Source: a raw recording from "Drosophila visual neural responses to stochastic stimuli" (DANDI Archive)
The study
The authors change ion channel expression in single cell types of the fly motion-detection circuit and ask how the timing of excitatory and inhibitory inputs relates to the speed tuning of the direction-selective T4 and T5 cells. T4 responds to light edges; Tm3 is one of its excitatory inputs.

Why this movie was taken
It is one of many recordings of visual responses, from control and manipulated flies, and was not chosen for what it shows. A living female fly with RNAi against the potassium channel slowpoke in Tm3 is imaged by two-photon microscopy (930 nm) in the optic lobe. Tm3 axons carry GCaMP6f, shown in grey, brighter when calcium rises. There is one panel. The 195 frames cover 0 to 59.69 s, about 0.31 s apart, each averaging 4 raw frames (1811-2590 of 11577), so faster changes are blurred. Times assume 13 Hz; the series header says 3 Hz, taken to be an error. Visual stimuli were used in the session, but what was shown here is not stored. Stripes or uniform flicker are probably stray stimulus light. Stored frames appear motion-corrected; jumps and black margins can remain, and 9 strongly shifted raw frames were moved back. Smoothing is 1 px, contrast fixed, enlargement 2x. Scale is not recorded; orientation may be rotated or mirrored.

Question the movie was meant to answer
Does calcium fluorescence in Tm3 axons change over time in this slowpoke RNAi fly during a visual-stimulus session, and if so, where and how?

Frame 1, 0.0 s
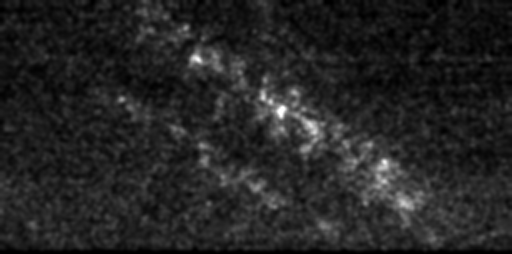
Tm3 neurons carry light-increment signals across the fly's medulla, each cell serving a small patch of visual space in a retinotopic array. From other work, photoreceptors signal through the lamina cell L1, whose glutamate inhibits Tm3. A brightening quiets L1 and so helps depolarize Tm3, but the ON response is not a single-synapse event: it needs both glutamate-gated and GABA receptors, and Tm3 keeps responding when its own GluClα is removed (PMC6845231). Calcium then enters its terminals and cholinergic release probably excites T4 dendrites in layer M10 (PMC5435463). T4 compares this input with differently timed excitation and inhibition from neighbouring columns to extract direction. Slowpoke is a BK channel, opened by depolarization and calcium together (PMC8660915), that helps repolarize the membrane. Its knockdown might therefore prolong or enlarge Tm3 calcium responses, although compensation by other channels could blunt this, and one fly without a control cannot show it.

At the start, the Tm3 arbors form two roughly parallel bands, as expected when many retinotopically arranged cells branch at the same depths. The brighter, broader band is probably the proximal medulla output layer and the fainter one another Tm3 layer, though orientation is unconfirmed. Fluorescence is patchy, with varicosity-sized bright spots along the stronger band, probably individual boutons or clustered terminals. These spots may reflect higher calcium, more GCaMP6f or more membrane in the focal plane; a single frame cannot separate these, so this serves as a reference, not a proven resting state.

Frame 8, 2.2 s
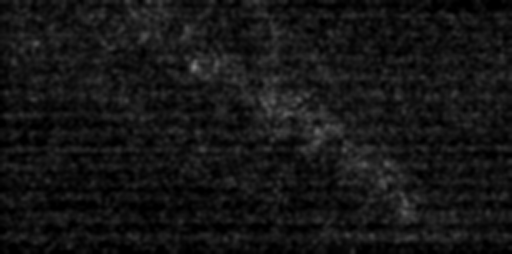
Tm3 terminals across the imaged stretch probably pass through a last brief calcium rise and then a shared fall. They are already bright, dim by about a third at 0.6 s, peak at 1.2 s and then fall, so that by 2.2 s the signal is only a fifth to a quarter of its peak and the weaker band nearly disappears. The boutons rise and fall nearly together, without a clear sweep along the columns, which suggests common drive, such as a light change reaching many columns, rather than a slow moving edge.

The stray display light hints at what that change might be. It drops sharply at 0.6 s, when the boutons dim, and returns before they peak; from 1.2 s it settles into regular stripes, and the boutons lose half their signal within about the next 0.6 s. Tm3 may therefore be losing excitation because a varying display has given way to a steadier one. Calcium extrusion and GCaMP6f unbinding would shape the decline. Movement out of focus could add to it, since the spots also lose sharpness, so the fall cannot yet be used to judge slowpoke's effect on recovery.

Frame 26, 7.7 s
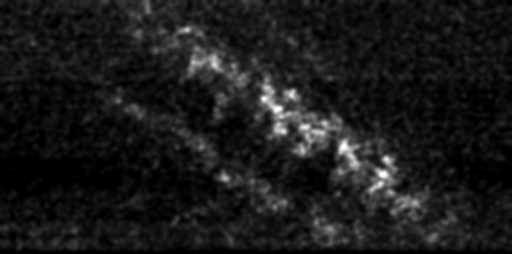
Tm3 terminals stay at low calcium for about four seconds, then pass through a second shared rise. Both bands are almost lost from 2.5 to 6.2 s, re-emerge at 6.5 to 6.8 s, dim slightly at 7.1 to 7.4 s, and by 7.7 s hold many sharp, bright boutons. GCaMP6f usually decays within about a second, so a trough this long means that excitation stays low. Darkness need not be the reason: stray light persists through the trough, but is steady and striped. From other work Tm3 responds only transiently to a light step (PMC6845231), so an unchanging display would leave it little driven. The stripes vanish and the background begins to fluctuate at 6.5 s as the boutons brighten, so a return to a varying display is my guess for the rise.

The stronger band recovers unevenly, with its lower end prominent at 6.5 to 6.8 s and the middle and upper stretches catching up by 7.7 s. That could reflect local stimulus timing, but does not establish a sweep.

Boutons return in nearly the same places, so lasting lateral drift is unlikely, though a reversible focus shift could still dim both layers. Without stimulus timing or a control, slowpoke's role remains untested.

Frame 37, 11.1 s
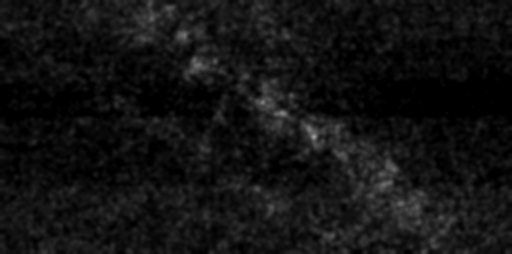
Tm3 terminals reach a shared calcium peak near 8.3 s, then probably lose calcium in stages, with one rebound. Boutons in both bands are brightest at 8.3 s, fall to a little over half that height by 8.9 to 9.2 s, recover to about three quarters at 9.5 s, and then drop from 9.8 s to about a fifth at 11.1 s. The rebound comes when the stray display light is brightest in this stretch, and the last drop comes as it dims, so fluctuating light probably renews and then withdraws the drive. The whole decline outlasts GCaMP6f's usual decay for that reason, without needing slow calcium clearance. Weakened BK repolarization could contribute, but the first fall was much faster, so slow recovery is not a consistent feature here.

The weaker band fades into the background by 10.5 s, while boutons in the middle of the stronger band persist. Relative to its own range the weaker band falls about as fast as the ends of the stronger band, so its low starting signal, rather than faster clearance in that layer, explains most of its early loss.

Many boutons stay sharp and in place through 10.5 s, making focus loss a weaker explanation for this decline than for the first. At 11.1 s they blur and a dark strip crosses the bands, so movement may exaggerate the last step.

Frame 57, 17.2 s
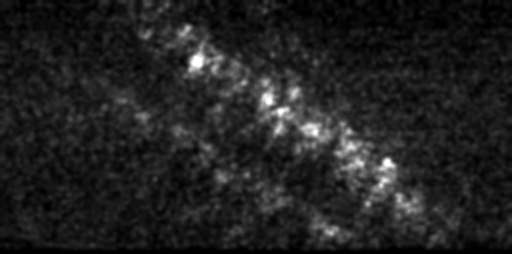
Tm3 terminals probably return to low calcium for about four seconds, then enter a third shared rise. First, boutons in the middle of the stronger band brighten again at 11.7 to 12.0 s, by more than a third over 11.1 s, while the upper end keeps fading. Regular display stripes return at 11.4 s, just before this, so the display change probably excites those terminals locally rather than leaving them merely slower to clear calcium. From about 13 to 16.3 s both bands nearly vanish, and by 17.2 s boutons along both are bright, so the onset takes about a second. A shared ON input releasing many cells from inhibition would fit this, though a fast-moving edge could look the same at this sampling.

The stripes cross the field through the whole trough and vanish at 16.6 s as the rise begins, the same order as near 6.5 s. Tm3 is thus quiet while the display is lit but steady, and active when its light fluctuates.

Boutons reappear at familiar positions, but a frame shift at 16.3 s leaves a return to focus possible. Slowpoke's role remains untested.

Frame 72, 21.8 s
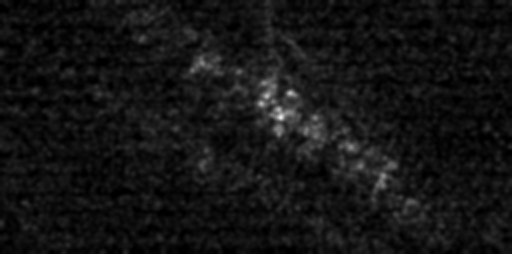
Tm3 terminals probably hold high calcium for about three seconds after the steep onset, then begin a third shared fall. The plateau is not flat. After 17.2 s boutons along both bands lose about a third of their signal until 18.5 s, when the display light is darkest, and then climb within 0.3 s to a maximum kept from 18.8 to 20.3 s. The dip survives allowance for background light and the boutons keep their layout, so it is probably neural: an ON transient that decays, followed by renewed drive as the light returns. Other work finds Tm3 responses to a light step transient (PMC6845231), so a plateau this long probably reflects a fluctuating stimulus. Prolonged depolarization after BK loss is also possible, but untested here.

By 20.9 s many boutons dim while a chain toward the lower end of the stronger band stays bright. The middle boutons brighten again at 21.2 s. Stripes are clear by 21.5 s, and by 21.8 s the lower chain has faded, the weaker band is nearly gone, and the middle boutons persist, as at 12.0 s. Those terminals may receive longer local drive, clear calcium more slowly or simply hold more GCaMP6f.

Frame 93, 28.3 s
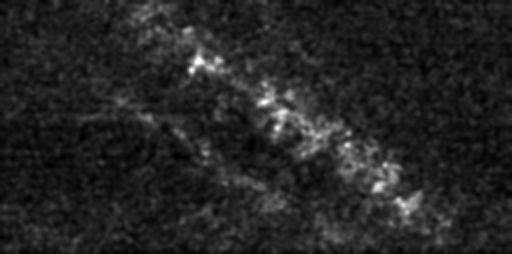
Tm3 terminals complete their third fall, probably stay at low calcium for about four seconds, then enter a fourth shared rise. The persistent middle boutons are only faint by 22.8 s, so their slower decline lasts about a second more. Both bands are nearly lost from 24.0 to 26.2 s and bright by 28.3 s. The rise halts on the way: a first increase at 26.8 s sinks back by 27.4 s before the larger one, much as the signal dipped early in the two previous rises. A dark, uneven display then fits weak initial drive, though the brain also jumps at 26.5 s, so movement may distort the start.

This rise comes about ten seconds after the last, which came about ten seconds after the one before, so a repeating stimulus is likelier than random focus shifts. Stray-light stripes again accompany the trough and are gone as the boutons brighten, as expected if Tm3 adapts to a steady display and is driven by a varying one.

A bouton cluster toward the lower end of the stronger band leads from 26.8 s, and the upper cluster catches up by 28.3 s. The same order near 7 s makes local stimulus timing more plausible, though uneven focus could mimic it. Slowpoke's role remains untested.

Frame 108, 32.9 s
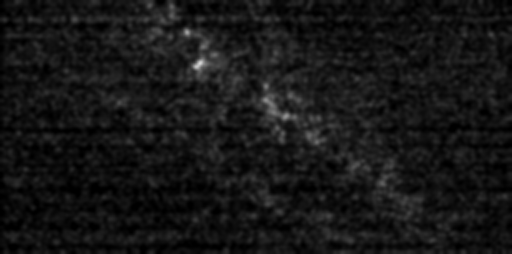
Tm3 terminals probably hold high calcium for almost four more seconds, then lose much of it in under a second. Boutons along both bands stay bright, with dips of about a third at 28.9 to 29.2 s and 30.8 to 31.1 s that coincide with darker moments of the display, so ongoing fluctuating light rather than slow calcium clearance probably sustains this plateau.

Stripes return at 31.4 s and the terminals then diverge. Within 0.3 s boutons in the middle of the stronger band gain about 70 per cent and the upper ones also brighten, while the lower end soon fades, falling by more than half by 32.3 s. The middle boutons lose half their signal only about 0.6 s after the lower end. A gain at the moment the display switches points to a new local drive, perhaps a light increase in those receptive fields, rather than delayed clearance.

By 32.9 s the weaker band is nearly lost and only a few upper and middle boutons remain, dim but in place. A fall this fast is compatible with GCaMP6f decay, and BK loss might have been expected to slow it. It comes about eleven seconds after the previous fall, so both rises and falls recur, supporting a repeating stimulus. Slowpoke's role remains untested.

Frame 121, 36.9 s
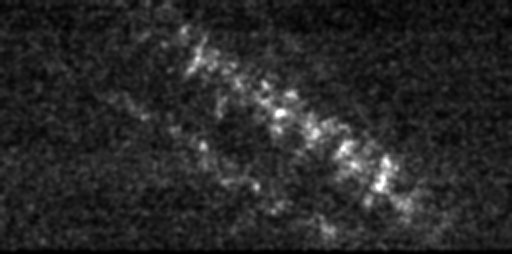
Tm3 terminals finish their fourth fall, probably stay at low calcium for about two to three seconds, then enter a fifth shared rise. A few upper and middle boutons remain faintly visible at 33.5 s, and both bands are nearly lost from 34.2 to 35.7 s. By 36.9 s boutons light up along both bands, mostly within the last 0.6 s and again about ten seconds after the previous rise. This recurrence strengthens the case for a repeating stimulus that drives many columns.

Boutons at the lower end of the stronger band brighten first at 36.3 s, as near 7 and 27 s, while the upper and middle stretches are still at their trough level; these follow together about 0.3 s later. A simple sweep from one end would bring the middle before the upper end, so region-to-region differences in stimulus timing, drive or sensitivity fit better.

The stripes vanish at 36.6 s and the background outside the bands lightens as the boutons brighten, compatible with a display change driving Tm3, perhaps a light increase. A return to focus could still sharpen the rise, and slowpoke's role remains untested.

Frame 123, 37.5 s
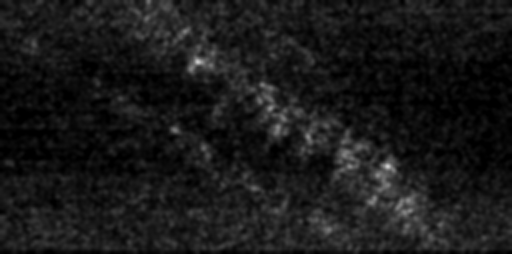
The Tm3 terminals dim only about half a second after their fifth rise, probably as a first ON response decays, with some movement adding to the loss. The background flashes bright at 36.9 s, when boutons light up, and is much darker at 37.2 s, when the middle and lower boutons of the stronger band are still bright. By 37.5 s both bands have lost almost half their signal and the weaker band is fainter. An ON cell whose calcium follows light increments with a short lag would behave this way, and similar early dips followed the second, third and fourth rises.

GCaMP6f can lose signal this fast if excitation pauses. However, the boutons also become grainy patches, their layout changes more than dimming alone usually brings, and a faint curved process stands out beside the stronger band. A small shift of the focal plane therefore probably exaggerates the dip. The earlier plateaus lasted about three to four seconds, so this need not be the end of the response.

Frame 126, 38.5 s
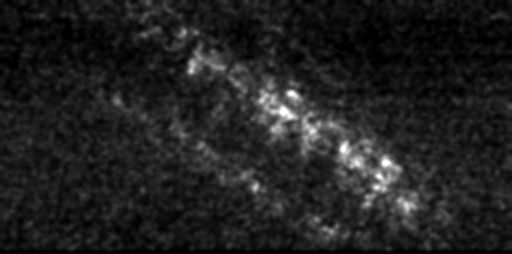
The Tm3 terminals are probably still in their fifth high-calcium phase, because the signal lost at 37.5 s returns within about 0.3 s. By 37.8 s small, sharp boutons fill the middle and lower stronger band again, and a chain of them lines the weaker band. GCaMP6f can rise this quickly if a brief pause in excitation ends, and the background lightens steadily from 37.2 to 38.2 s, so renewed light drive is plausible. The sharpness returns together with the brightness, so a return to the focal plane probably contributes too.

Between 37.8 and 38.5 s the middle of the stronger band gains about a third, while boutons in the weaker band lose about a sixth. The upper stronger band also stops gaining, so this need not be a difference between layers; the middle terminals may simply be receiving more drive, and the weaker band's low signal makes it easier to lose. The lower boutons merge into a streak at 38.2 s and are separate again at 38.5 s, so movement still blurs this stretch and limits any reading of slowpoke's effect on sub-second kinetics.

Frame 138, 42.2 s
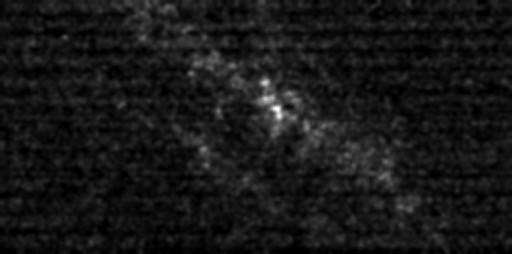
Tm3 terminals stay in their fifth high-calcium phase until about 40.9 s, then begin a shared fall. The plateau is uneven: boutons along the stronger band dim at 39.1 s, partly recover by 39.7 s and are bright again at 40.3 to 40.9 s. Because their layout is kept and the display darkens just before the dip, a brief drop in light drive followed by renewed drive is the likeliest cause. The weaker band also brightens again by 40.3 s, so its dimming near 38.5 s was not an early end to that layer's response.

By 41.5 s most boutons have dimmed while a pair toward the lower end stays bright. Stripes return at about this time, and the middle cluster then brightens by nearly half at 41.8 s while the lower end keeps falling. By 42.2 s the pair has nearly gone and only the middle cluster remains strong. It has outlasted its neighbours in earlier falls, but a renewed gain cannot come from slow clearance or from more GCaMP6f alone, so a local drive evoked by the display change is likelier. The fall comes nine to ten seconds after the last, supporting a repeating stimulus; slowpoke's role remains untested.

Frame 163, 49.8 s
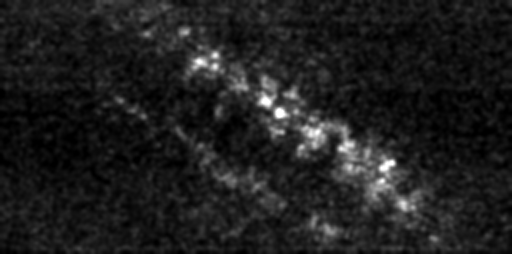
Tm3 terminals complete their fifth fall, probably stay at low calcium for about three seconds, then enter a sixth shared rise. The persistent middle cluster is only faint by 43.4 s, so it again outlasts its neighbours by about a second. Both bands stay nearly lost through 45.8 s under steady stripes, which end at 46.5 s. The brain jolts at that moment, and by 47.4 s boutons along both bands are bright, about ten seconds after the previous rise, as a repeating stimulus predicts. The lower end leads again: it is well up at 47.1 s, when the middle has barely begun, and the middle does not reach half its usual height until about 49.5 s.

The high-calcium phase is uneven: boutons dim from 47.7 to 48.6 s, recover in steps and by 49.8 s exceed their 47.4 s level. Upper boutons dim while the background around them lightens, so loss of stray light does not explain the dip there. An ON transient, a pause and renewed drive are plausible, but altered bouton outlines allow a small focus shift. The weaker band gains little by 49.8 s, and so do the upper boutons of the stronger band, while the middle gains most, so the difference follows position along the array as much as layer. Slowpoke's role remains untested.

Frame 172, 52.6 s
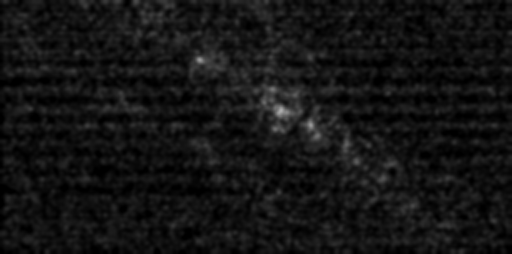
Tm3 terminals hold their sixth high-calcium phase until about 51.1 s, then begin a sixth shared fall, ten seconds after the last, as a repeating stimulus predicts. A dip at 50.2 to 50.5 s, when boutons dim along both bands, reverses by 51.1 s; a pause in excitation fits this, with a small focus shift possible.

The fall is staged. Stripes return at about 51.4 s. By 51.7 s the weaker band and lower end of the stronger band have dimmed, while the middle boutons have brightened by about a fifth over 51.4 s. By 52.3 s the upper boutons are dim too, but the middle cluster is still sharp, and only at 52.6 s does it fade. Lower boutons were about as bright as this cluster at 49.8 s, so higher GCaMP6f content alone explains its persistence poorly, and slow calcium clearance would not make it brighten. A local drive evoked when the display changes is likelier, as at 31.7 and 41.8 s. Its sharpness at 52.3 s argues against focus loss across the whole field. Whether slowpoke loss contributes remains untested.

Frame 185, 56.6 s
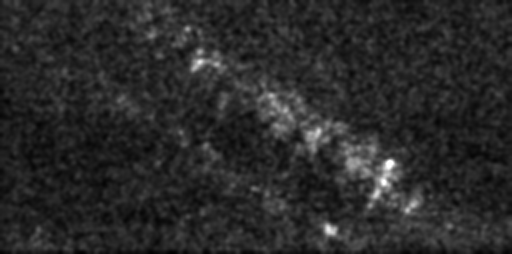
Tm3 terminals complete their sixth fall, probably stay at low calcium for about three seconds, then enter a seventh shared rise. The middle boutons remain faintly visible to 53.8 s, and both bands are nearly lost from 54.8 to 56.0 s. By 56.6 s boutons along the stronger band are bright, about ten seconds after the previous rise, which again favours a repeating stimulus.

The lower end is strongest: a short chain of boutons running across the band, possibly one Tm3 terminal, outshines the middle cluster, and a bright bouton appears nearby at the lower end of the weaker band. Other work places Tm3 processes between medulla columns rather than one in each (PMC5435463), so this chain need not mark a single column. The middle cluster thus tends to rise less promptly as well as fall later, and both layers share the lead at their lower ends. Local stimulus timing explains this better than slow calcium clearance.

Faint stripes persist to 56.3 s, while boutons are dim, and disappear at 56.6 s, when the background is also at its brightest of the movie so far and the boutons light up. This again fits a change of display that drives Tm3. Slowpoke's role remains untested.

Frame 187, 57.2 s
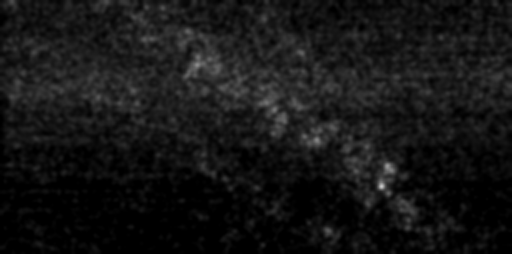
Tm3 terminals are probably still early in their seventh high-calcium phase, but their signal drops sharply about 0.6 s after the rise. At 56.9 s the middle boutons of the stronger band are about as bright and sharper, while the lower-end chain has lost part of its length and the bright bouton near the end of the weaker band is almost gone. By 57.2 s boutons along both bands are dim, though a pair in the lower-end chain stays clear.

Background light added to the picture does not explain this, because the middle boutons dim as the strip around them lightens. The display as a whole, however, falls from its brightest at 56.6 s to less than half by 57.2 s, so the cells may be losing drive. Similar early dips, all reversed, followed each rise since the second. An initial ON transient followed by a pause is therefore the likelier explanation, and the dim boutons keep much of their usual layout, which gives a focus shift less weight, though the fly may still be moving. Whether this dip reverses is not yet visible, and slowpoke's role remains untested.

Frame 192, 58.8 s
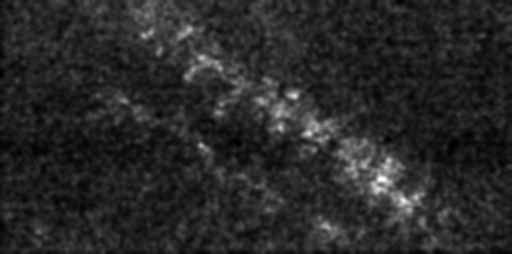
Tm3 terminals probably resume their seventh high-calcium phase after a longer dip than most earlier ones, about 1.5 s. Boutons along the stronger band stay at a low to intermediate level from 57.2 to 58.5 s, then brighten together within 0.3 s, and a chain of boutons in the weaker band strengthens with them. The background is dim or uneven through the dip, darkest at 58.2 s, and bright at 58.8 s. The boutons gain much more than the background does, so added stray light cannot be the whole cause; more probably the same light that leaks into the picture drives the cells.

The lower-end pair is recognisable at 57.5 s and again at 58.5 s while its neighbours are dim, which favours a real drop in calcium over loss of focus throughout. The blurred outlines at 57.8 and 58.8 s still point to some movement. A display whose light fluctuates during each cycle, exciting many cells at each brightening, fits best, on top of a transient first response. GCaMP6f would smooth faster changes, and slowpoke's role remains untested.

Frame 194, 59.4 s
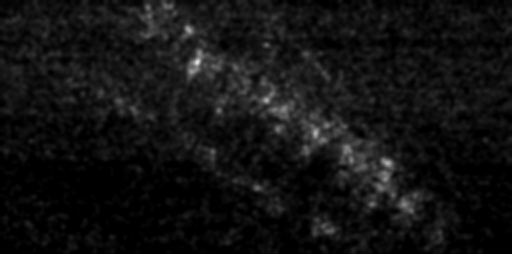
Tm3 terminals carry the renewed calcium rise to a brief peak at 59.1 s, then lose almost half of the signal within about 0.3 s. At the peak, boutons along the stronger band become sharper and brighter while the background around its upper and middle stretches darkens, so stray light does not explain the gain there. By 59.4 s nearly all have dimmed, most still in place.

The display light falls to well under half between 59.1 and 59.4 s, so a pause in ON excitation is the likelier main cause, as in earlier dips that accompanied a darkening. However, a fine process beside the upper band becomes clearer even as boutons fade, so a small focus shift probably contributes. The middle cluster does not outlast its neighbours, and the ten-second rhythm predicts the next fall near 61 s, so this is more likely another dip than the end of the response. Slowpoke's role remains untested.

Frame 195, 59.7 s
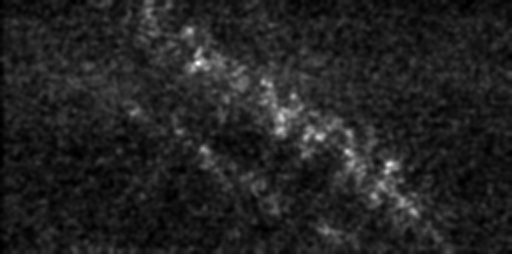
Tm3 terminals are probably still in their seventh high-calcium phase when the recording ends, because the dip at 59.4 s partly reverses within 0.3 s. Boutons in the middle and lower stronger band brighten and sharpen, while upper ones change less. In the weaker band one bouton sharpens, but others toward its lower end fade. The display light returns in the same interval, so renewed ON drive is plausible. The lighter background alone does not explain the sharpening, and the fine process beside the upper band fades, so a return of focus probably contributes as well.

Over the minute, Tm3 fluorescence rises and falls together across many columns about every ten seconds. Low phases accompany a steady, striped background and high phases a fluctuating one, each lasting about five seconds, so a repeating stimulus that alternates between a steady and a varying display is the simplest explanation, with local differences in timing. Without stimulus records or a control fly given a known matching stimulus, slowpoke's role remains untested.

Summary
Tm3 neurons carry light-increment signals to T4. From other work, brightening quiets the glutamatergic lamina cell L1, but ON responses in Tm3 need GABAergic as well as glutamatergic inhibition (PMC6845231); calcium then enters the terminals and acetylcholine probably excites T4 (PMC5435463). Here boutons of many columns, in two bands that are probably different Tm3 layers, brighten and dim largely together. The movie opens in a high phase that ends after 1.2 s. Shared rises then begin near 6.5, 16.6, 26.8, 36.6, 46.8 and 56.6 s, about every ten seconds, and the bands nearly vanish between them, for example at 13.2-16.3, 24.0-26.2 and 34.2-35.7 s. The stray light alternates with them: steady stripes fill each trough and begin up to about a second before most falls, whereas in the high phases the light fluctuates. Tm3 thus appears quiet under a steady display and active under a varying one, as expected of a cell with transient ON responses. The stimulus itself is inferred. Focus shifts, and jumps at 16.3, 26.5 and 46.5 s, distort individual steps.

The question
Yes for the change over time, no for its cause. Tm3 fluorescence rises to roughly four to six times its trough level at nearly fixed bouton positions, with larger signals in the stronger band. Shared rises by 17.2, 28.3 and 47.4 s, and falls at 20.9-22.8, 32.9 and 51.7-53.8 s, show this best. Within high phases the signal rises with the background light in the same and the preceding 0.3 s and is lower 0.6-0.9 s after a brightening, so many dips (18.5, 30.8, 57.2-58.5 s) probably reflect lost light drive. Some, such as 37.5 and 59.4 s, also include movement. Local timing differs: the lower ends of both bands lead the rises and fall early, and the middle boutons lag. Other flies of the dataset show similar ten-second alternation of stray light, but their Tm3 signals follow it strongly, weakly or hardly at all within the knockdown group, and irregularly in two controls, so no effect of slowpoke RNAi can be read from this movie.

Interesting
Middle boutons of the stronger band outlast their neighbours in most falls, and in four of them (11.7, 31.7, 41.8, 51.7 s) they brighten just after the stripes return while the lower end stays flat or falls. Slow clearance cannot produce a gain, so a local response to the display change is likelier. Confidence is moderate. Mapping each bouton's receptive field and reversing the order of the displays would test it.

Every rise from the second onward is followed within about 1.5 s by a dip (7.1-7.4, 17.5-18.5, 27.4, 37.5, 47.7-48.6, 57.2-58.5 s). An ON transient followed by light-driven fluctuation fits, and BK loss might alter its shape. Confidence is moderate for the light link and low for any role of slowpoke. Unaveraged frames, stimulus records and control flies given the same stimulus would test this.

The weaker band seems to fade first (10.5, 32.9, 51.7 s), but relative to its own range it falls about as fast as the ends of the stronger band, and its lower end leads the rises too. Timing therefore follows position in the retinotopic array more than layer. Confidence is moderate. Comparing both layers of single labelled Tm3 cells would settle it.

